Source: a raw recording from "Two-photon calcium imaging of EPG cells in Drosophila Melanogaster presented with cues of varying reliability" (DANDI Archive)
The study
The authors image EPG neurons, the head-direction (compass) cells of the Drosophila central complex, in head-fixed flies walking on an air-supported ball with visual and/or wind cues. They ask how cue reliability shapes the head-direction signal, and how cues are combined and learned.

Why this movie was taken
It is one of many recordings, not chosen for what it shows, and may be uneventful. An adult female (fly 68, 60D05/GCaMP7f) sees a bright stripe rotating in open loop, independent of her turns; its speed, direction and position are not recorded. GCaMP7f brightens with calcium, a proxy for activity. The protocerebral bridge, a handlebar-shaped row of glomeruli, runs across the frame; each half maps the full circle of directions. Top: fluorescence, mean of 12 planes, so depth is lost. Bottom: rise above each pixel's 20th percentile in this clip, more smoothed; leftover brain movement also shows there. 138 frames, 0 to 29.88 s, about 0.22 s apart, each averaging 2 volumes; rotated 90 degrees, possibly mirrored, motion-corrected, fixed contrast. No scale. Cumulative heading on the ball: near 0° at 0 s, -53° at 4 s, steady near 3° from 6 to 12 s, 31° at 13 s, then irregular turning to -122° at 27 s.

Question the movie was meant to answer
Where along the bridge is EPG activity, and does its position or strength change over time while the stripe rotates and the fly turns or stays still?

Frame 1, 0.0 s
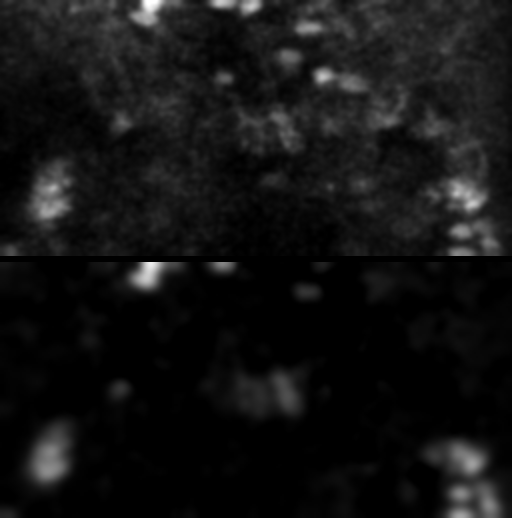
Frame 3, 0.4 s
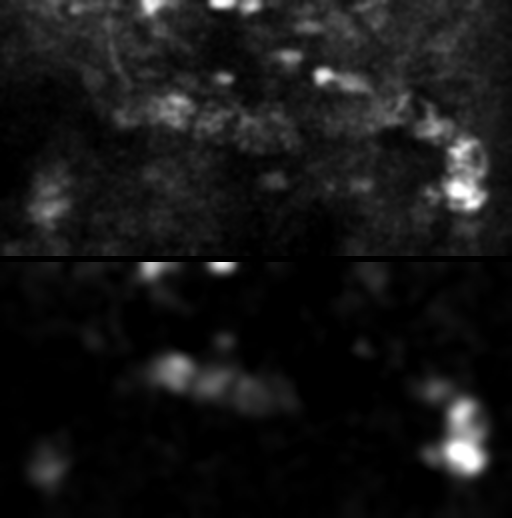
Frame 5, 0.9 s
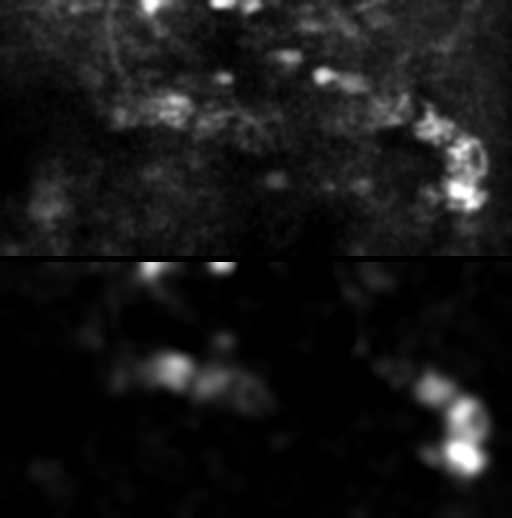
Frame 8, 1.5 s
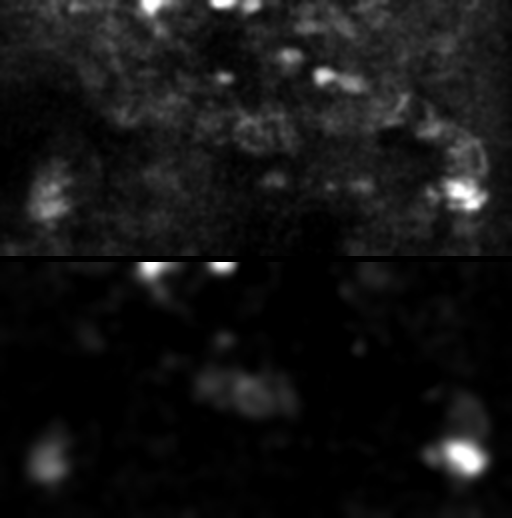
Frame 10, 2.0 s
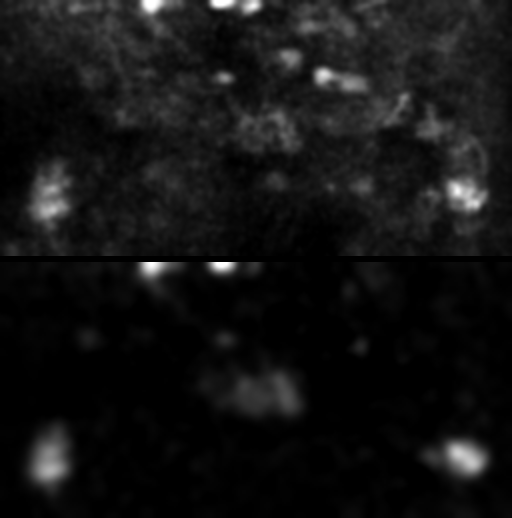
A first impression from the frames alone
The bump swings out and back on a clock of about 1.93 s instead of rotating or holding still. Seen: both bridge copies shift together, out and back, about 15 times in 29 s. The beat persists while ball heading stays near 3° (6-12 s) and while heading drifts steadily to -122°. Each cycle spans about 9 frames and the motion is smooth. Inference: the stripe rotates too fast to capture the bump, so it tugs the bump forward and then back on each pass, against self-motion or stored heading. Stripe position and speed are not recorded, and fast rhythmic turning is hidden by once-a-second heading.

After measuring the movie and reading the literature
A circling stripe makes the compass bump rock
While a bright stripe circled a fly, the activity bump in its brain compass rocked back and forth about every two seconds in 14 of 15 cycles instead of going round; in two other recordings with nearly the same beat, cycles were a mixture of full laps and returns without a lap.

What would settle the cause, stripe position, full-rate yaw and darkness, is not in the files. The stripe as pacemaker is therefore inferred.

SEEN. The bump rocks in 14 of 15 cycles; 1 of 15 is a full lap, at about 14 s. The period is 1.949 s (95% 1.940-1.959), both bridge halves agree (r = 0.99) and the median swing is 101°. One period explains 52% of the signal; block-shuffled time reaches 14.5% at most. A truly rotating bump, passed through measured gain, frame averaging and calcium blur, stays rotating (index 0.96-1.00; here about 0), and so does a static-plus-rotating sum (0.95). Projection and averaging did not make it. One control patch carries a small 1.93 s component (8.5%), so slight motion or spill-over exists.

NOT RHYTHMIC TURNING, mostly. From 6 to 12 s the heading is constant while the bump spans 112°; hidden yaw is at most 3.5°. A second fly on a still ball beats at 1.940 s. During walking, yaw is not bounded.

CAUSE, inferred. The protocol's fastest stripes turn in 2.0 and 1.8 s. The beat is in 2 of 5 other movies and absent in 3 of 5, one of them closed loop. Across the three fast-beat movies, 27 of 45 cycles return to the start and 18 of 45 make a near-full lap, none in between; in fly 63 near-180° jumps make that sorting uncertain. Against it: no period equals a nominal one (2.00 s explains 7-32% of variance, best fits 47-68%), and the same fly's two movies differ beyond error. A slightly fast stimulus clock and drifting offset could explain this, untested.

MECHANISM, untested. A position-dependent pull explains 56% of bump velocity over the clip, a common beat 5%; but within each epoch the common beat does about as well or better (0.56, 0.74 against 0.59, 0.68), and split-half prediction is weak. So 'pull' rests on one relocation. The reader's 'too fast to capture' is contradicted as a rule: the same fly laps in 10 of 15 cycles at a 1.90 s beat. An uneven map with two favoured places is possible, no better than even.

NOVELTY. Nearest is a model in which a ring attractor oscillates when a cue is too fast (PMC11365315). What remains is an imaged case: one movie of sustained rocking, two flies with returning cycles. The source's Extended Data Fig. 7, which uses this stimulus, was not visible.

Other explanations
Rhythmic turning by the fly (6%): would push the bump alike at every position. Against: yaw at most 3.5° at 6-12 s and a still-ball fly with a similar beat. For it: within each epoch a common beat fits well, and yaw is unbounded while the fly turns.
Static bump plus weaker rotating visual bump (4%): predicts a travelling wave, index 0.95; seen about 0.
Projection, averaging, calcium blur or uneven gain acting on a rotating bump (1%): simulated index 0.96-1.00 and 15.3 net turns, against about 0 and 1 lap.
Brain motion or display (1%): little beat in shifts and cell bodies; a small 8.5% component in one patch.
Intrinsic ~2 s oscillator (8%): against, absent in 3 of 5 movies. For it: periods differ from nominal stripe periods. Darkness needed.
Within the stripe explanation: (a) uniform pull by a rotating cue that fails to capture, expected to leave drift, which is not seen about either set point; (b) uneven visual map with two nearly opposite favoured places (standing fraction 0.95-0.97; two-place alternation in fly 63 in both its movies). About even. Both rotation senses fit but unequally (1.06 and 2.04 rad/s), which speaks against a purely standing drive, and the standing fraction is also expected of any rocking bump.

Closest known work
Nearest: PMC11365315 (opened, passages). Ring-attractor model that stops following an external cue above a speed limit and oscillates between cue and self-motion signal. Same idea; theory only, no imaging. Left as new: an imaged bump rocking about a held place in 14 of 15 cycles in one movie.
PMC12321575 (opened, passages): same data set and stimulus; rocking not found in passages read, Extended Data Fig. 7 unseen.
PMC9729112 (opened, passages): EPG imaging with an open-loop bar at about 18°/s, per-cycle mutual information; far slower, about learning; excludes cue positions behind the fly as probably unseen.
PMC3866453 (opened, passages): rodent model, displaced cue pulls the head-direction packet part-way; no rotating cue.
PMC12724720 (opened, passages): EPG plasticity and bump-cue offsets; no fast open-loop rotation in the passages.
PMC5440168 (opened): no match for open loop or oscillation.
Classic reports on compass jumps, flows and visual remapping did not come up and were not read.

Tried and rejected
Unwrapped-phase peak as period (2.14 s): dominated by the lap and relocation, so position-wise fits were used. Static attraction term: adds 0.01 R² and worsens split-half prediction, so a fixed anchor is not shown. The ~140° relocation cannot separate rotating from standing drive: both predict nearly the same phase flip (inference). Different stripe speeds for 1.90 and 1.95 s: 180 and 200°/s would differ by 10%, seen 2.6%. Position-independent beat: rejected over the whole clip (5%) but not within epochs. My earlier statement that rocking was seen in 0 of 5 other movies was too strong: single returning cycles occur in 2 of 5, long runs in none.

